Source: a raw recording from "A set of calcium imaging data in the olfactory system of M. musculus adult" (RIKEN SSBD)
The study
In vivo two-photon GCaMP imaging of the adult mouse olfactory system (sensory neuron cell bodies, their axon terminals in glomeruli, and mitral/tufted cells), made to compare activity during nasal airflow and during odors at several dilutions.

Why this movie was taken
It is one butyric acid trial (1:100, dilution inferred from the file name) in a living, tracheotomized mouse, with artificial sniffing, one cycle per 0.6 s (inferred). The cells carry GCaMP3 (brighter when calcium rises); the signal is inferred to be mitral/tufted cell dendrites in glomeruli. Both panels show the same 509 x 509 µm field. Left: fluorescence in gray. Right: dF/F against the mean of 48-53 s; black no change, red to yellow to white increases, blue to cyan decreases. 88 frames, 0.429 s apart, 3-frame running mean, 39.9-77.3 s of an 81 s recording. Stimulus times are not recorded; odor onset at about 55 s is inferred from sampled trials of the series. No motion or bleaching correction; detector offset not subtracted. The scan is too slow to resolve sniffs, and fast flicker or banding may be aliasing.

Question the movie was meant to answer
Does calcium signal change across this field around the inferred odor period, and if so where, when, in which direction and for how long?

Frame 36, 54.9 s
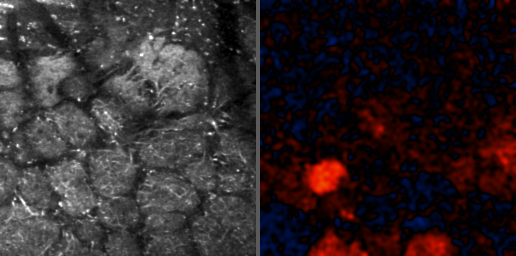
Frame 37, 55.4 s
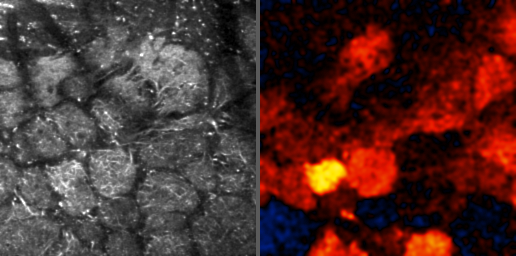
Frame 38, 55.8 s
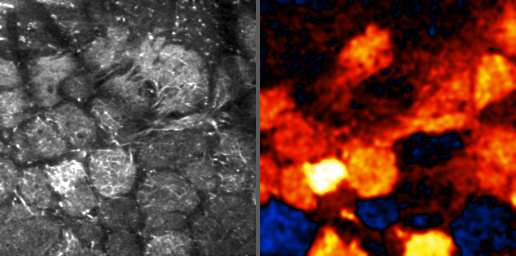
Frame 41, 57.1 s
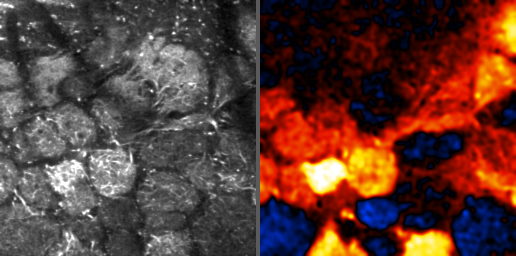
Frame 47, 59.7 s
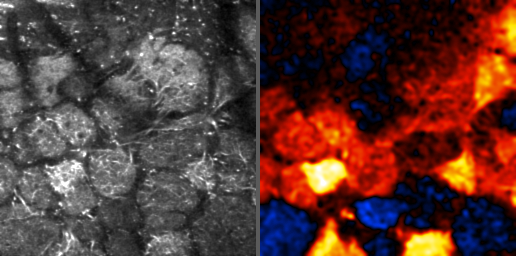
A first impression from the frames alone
One glomerulus marks both edges of the inferred odor period: a two-second rise, an undershoot, then a return. Seen: calcium fills the tuft and tail by 55.4 s, peaks near 56.2 s, is almost gone by 57.1 s, stays slightly low through most of the period when its neighbours are high, then refills the same tuft and tail from 68.7 s and outlasts many other rises. Known: mitral/tufted cells can adapt, be inhibited and rebound. Inference: its cells may signal odor change rather than odor presence, or strong inhibition may truncate a continuing input and release it at odor end. The tuft and tail move together, so this is a cell-level event and not a patch of neuropil. My notes say the sequence repeats in three trials.

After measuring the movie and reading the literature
A glomerulus active as odor starts and ends
In the smell centre of a living mouse, one cluster of nerve endings brightened briefly when the odor probably began, fell quiet while its active neighbours stayed bright, and brightened again about a second after they faded, in all three trials examined, but the cause is untested.

The tests that would decide the meaning cannot be run: there is no valve log, one odor duration, no airflow-only trial and no image of sensory input. What follows establishes a time course, not a cause.

When butyric acid presumably reaches this mouse's nose, many glomeruli brighten and most stay above baseline for about 12 s. One dim tailed glomerulus behaves differently in 3 of 3 trials. It rises 70-75%, with a first peak about 1.4 s wide, and is quiet from about 58 s. It sits 4-7% below baseline, weakly in one trial, while nearby tissue is slightly up; this dip has nearly gone before the second rise. From about 68.7 s the same outline refills to 40-59% and fades slowly past the end of the excerpt. Tuft and tail move together, correlation 0.98-0.99, which shows one glomerular unit and no more.

The running mean over three frames smears timing by up to about 0.4 s, but cannot make two events separated by 12 s. Drift, bleaching, saturation and scatter do not explain the rises. Blood absorption was not tested and could add to the small dip.

Of 16 ROIs that rise early in all trials, 1 is quiet in the middle in all three; an edge patch does so in two. But 5 of the 16 climb again after 68 s, so the later rise is not private. It also comes 1.1-1.3 s after the neighbours' half-fall, and later than recovery in a strongly suppressed glomerulus. These results count against a simple edge detector or immediate release from inhibition.

A common late drive, such as residual odor or a flow transient after valve closure, fits the shared climb. If this glomerulus prefers intermediate concentration, it would respond on the way up and down; such non-monotonic glomeruli are common. Against this, 11 of 16 driven ROIs show no qualifying climb, the glomerulus is not visibly earlier than others, and residual odor does not explain the brief dip at 68 s. Release from inhibition and transient sensory input remain open; the literature points both ways on whether such dynamics arise in the input.

The nearest known result is two-photon imaging in which 28 of 500 mitral/tufted glomerular measurements showed both on and off responses (PMC8474650). OFF responses that track odor duration are documented in juxtaglomerular cells. What is added here is one well-repeated case from one field, with a delayed, partly shared second phase. The source paper was not reachable; the file name ties the recording to its Figure S4A-S4B, which may plot it.

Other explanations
1. Network inhibition with release or rebound at odor end (about 0.3). For: undershoot; one strongly suppressed glomerulus (110,215), -21 to -25% mid-odor in 3 of 3 trials, recovers from 67.5-68.2 s. Against: that recovery comes about 1 s earlier than the second rise; the rise lasts more than 8 s; undershoot is nearly gone before it.
2. Transient sensory input with a sensory after-response: adaptation or depolarization block (about 0.2). Input not imaged. PMC8059884 found input and mitral/tufted calcium closely matched, including suppressed cases; against it, PMC8474650 found on-and-off responses in output but not in input.
3. Valve, airflow or pressure transient after the odor (about 0.12). For: 5 of 16 driven ROIs share the late climb. Needs airflow-only trials.
4. Motion, focus, bleaching, scatter or blood absorption (under 0.03 for the two rises; blood absorption could contribute to the small undershoot and was not tested).
5. Fixed delay from onset instead of offset: a timing alternative, not excluded, because there is one odor duration. Movie 4 is late on onset, on neighbours' fall and on second rise, so it does not discriminate.

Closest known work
PMC8474650 (opened, passages), nearest. Mouse two-photon mitral/tufted glomerular calcium: 28 of 500 glomerular measurements had both an on and an off response, 2 of 500 an off response only; not seen in input. Same: class of response and preparation type. Differs: 3-s pulses and other odors; the passages read do not describe an undershoot or a lag. Left as new: only details of one case (small undershoot, slow second phase about 1 s after neighbours fall, shared by 4 other driven glomeruli).
PMC3578271 (opened, passages). OFF responses in juxtaglomerular cells and 2% of 91 glomerular regions; in OFF cells latency followed odor duration; some inhibited cells rebounded. Organic calcium dyes; the duration test is what is missing here.
PMC4219419 (opened, passages). Occasional mitral off-responses; none in almost 1000 external tufted cell-odor pairs.
PMC11908152 (opened, passages; preprint). Nearly half of mitral/tufted glomeruli rise then fall with concentration; does not test post-odor rises in the passages read.
PMC6397952 (opened, passages). Units signal increments or decrements of concentration.
PMC8059884 (opened, passages). Glutamate input has diverse dynamics matching output; 3.5% of pairs biphasic.

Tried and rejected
Motion or focus, bleaching, and neighbour scatter as the cause of the two rises: rejected. Averaging: the 3-frame running mean is visible in the pixel noise (autocorrelation 0.66-0.71, 0.26-0.36, near zero at lags 1-3). It smears timing by up to about 0.4 s and broadens the first peak, but cannot create a 12-s quiet gap, or a negative dip with 48-53 s normalization. Display gamma and offset affect amplitudes, not sign or order. The excerpt ends at 77.3 s, so the return to baseline is unseen. 'One glomerulus marks the end' rejected: 5 of 16 driven ROIs climb. The 99-px ON-trough-OFF patch at (247,113) was followed up: similar in 2 of 3 trials, does not reach criterion, left open. Onset latency as a test of sensitivity: inconclusive at 0.43 s per frame. A check failed on a syntax error and was rerun as; a check returned nothing because the search limit was reached.

